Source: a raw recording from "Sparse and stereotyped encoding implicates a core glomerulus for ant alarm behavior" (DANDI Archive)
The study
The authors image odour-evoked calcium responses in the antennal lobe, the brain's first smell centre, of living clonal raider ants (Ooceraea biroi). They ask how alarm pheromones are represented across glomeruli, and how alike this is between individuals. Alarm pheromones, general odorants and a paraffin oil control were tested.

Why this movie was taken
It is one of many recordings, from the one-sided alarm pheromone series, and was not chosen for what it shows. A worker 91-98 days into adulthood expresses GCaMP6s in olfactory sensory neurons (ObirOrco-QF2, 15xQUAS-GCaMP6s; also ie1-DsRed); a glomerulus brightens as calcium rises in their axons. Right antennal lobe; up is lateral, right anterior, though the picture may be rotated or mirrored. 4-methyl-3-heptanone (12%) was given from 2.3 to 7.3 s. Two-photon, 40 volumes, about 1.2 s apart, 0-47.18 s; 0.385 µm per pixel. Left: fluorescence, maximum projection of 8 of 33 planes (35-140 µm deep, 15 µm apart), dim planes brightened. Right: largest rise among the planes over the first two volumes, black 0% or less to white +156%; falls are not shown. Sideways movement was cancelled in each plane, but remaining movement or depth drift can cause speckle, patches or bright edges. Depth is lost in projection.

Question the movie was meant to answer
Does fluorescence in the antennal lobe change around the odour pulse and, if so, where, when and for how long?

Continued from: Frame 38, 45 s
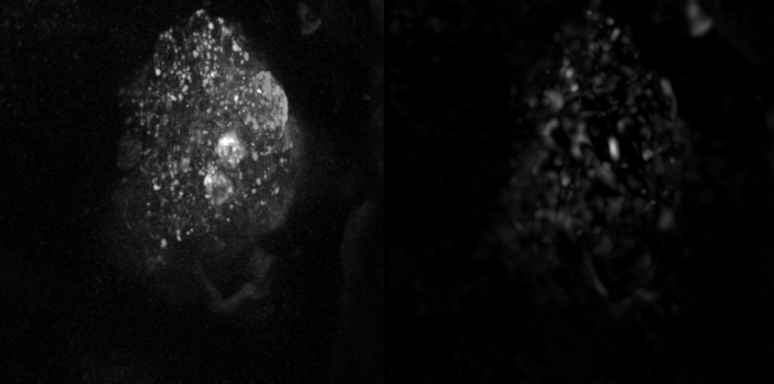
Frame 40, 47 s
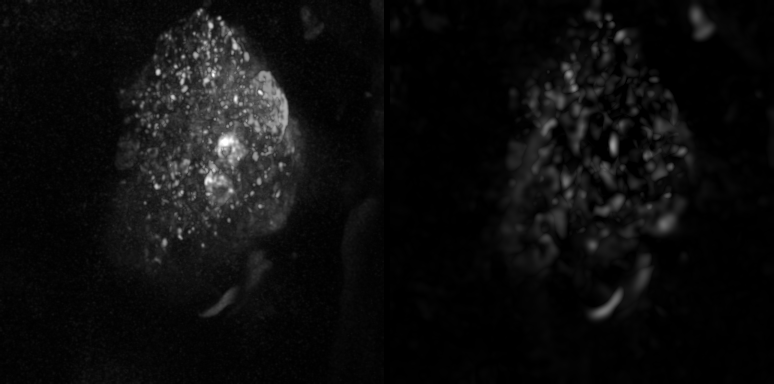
The brain has probably rocked once more as the recording ends, about 40 s after the pheromone pulse. The antennal lobe first holds its pattern for one volume. Then the curved band separates into two streaks that rise strongly, while the anterior-medial patch regains strength, a curved remnant of the posterior-medial ring appears and a patch brightens medial to the lower central body. New sensory firing would not reshape the band.

The upper body's rise narrows but survives this step, so its link to the band's shape is looser than I implied at 45 s. Intermittent calcium in its axons is possible, though planes scanned in turn could also decouple them. The lower body's weak rise persists too, at about 40%, far below its plateau of about 150%.

These late changes mostly follow movement, and no lobe-wide response appears. The lower body's slow rise and fall fits a sparse odour response better, with the posterior-lateral spot a second candidate. Earlier work in this species found that 4-methyl-3-heptanone activated a median of only two glomeruli in two-month-old workers (PMC11265976); others could be masked by this movement or lie in planes not shown.

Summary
Olfactory sensory neurons carry odour signals from the antenna into the antennal lobe's glomeruli, where GCaMP6s reports calcium in their axon terminals. Before the pheromone (0-1 s), the lobe already showed two very bright central bodies, a distinct anterior region and many puncta. During the pulse (2.3-7.3 s), sensory axons showed no lobe-wide activation. A posterior-lateral spot rose at 5 s, peaked near 90% about 14 s, and declined to roughly 45% after 38 s. Rises appeared on the lateral side of both central bodies by 7 s. The lower one reached about 150% by 10 s and, with dips, stayed near that level to about 22 s, fell to about 75-100% at 23-28 s, and was usually 60% or less afterwards.

The brain meanwhile moved, probably in depth, between a few recurring positions. Strong patches came and went within one volume (23-24 s, 42-45 s) as tissue outlines changed. A larger lurch at 35 s abolished most earlier rises and produced a strong anterior crescent; recovery by 38 s was incomplete.

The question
Yes, probably, but in few places. The best candidate for an odour response is the lower central body: it begins to rise late in the pulse, climbs steeply at 7-10 s, stays high for about 12 s and declines by about 29 s. Movement alone explains this poorly. At 5, 10, 17 and 29 s the lobe's texture matched the first volume about equally well, yet the rise was about 30%, 150%, 150% and 45%. A repeat recording from this ant with the same odour shows rises on the same two bodies from about 7 s, fading by about 30 s. With a different odorant, 6-methyl-5-hepten-2-one, the lower body does not rise. The posterior-lateral spot is a second candidate, since a comparable site also rises at 5 s in the repeat. The upper body is less certain, because it also rises slowly with the other odorant and its late patches follow movement. In related recordings responses were typically not detected in the first five volumes, and 4-methyl-3-heptanone activated a median of only two glomeruli in two-month-old workers (PMC11265976).

Exact onset, size and duration remain uncertain. The two-volume baseline was disturbed by movement at 1 s, the lower body's peak exceeds the displayed range, its rise fills only part of the body, and no paraffin oil trial was available to compare. The volumes at 4-7 s argue against strong, widespread activation in the planes shown.

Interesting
1. The two central bodies are far brighter than their surroundings and often ring-like with a dark core. They may be glomeruli with dense axons, high reporter expression or high resting calcium, with terminals near the rim. I am moderately sure they are distinct structures, but not of the cause. Synaptic and calcium-independent axonal labels could separate these.

2. Bright puncta fill much of the lobe of this old worker. They could be axonal swellings, reporter aggregates or age-related autofluorescent granules. My confidence in any one is low. Comparing young and old workers, with and without GCaMP, and testing spectra would help.

3. The brain revisits similar positions, with its largest lurch about 28 s after odour and another shift at 1-2 s. Two other recordings from this ant show similar lurches at about 40-44 s, and one at about 2 s, so they are not locked to the odour. Haemolymph pumping or muscle contraction could drive them. I am fairly sure of movement and doubt a link to odour. Repeated odour and paraffin oil trials with muscle recordings and a calcium-independent reference signal would test it.

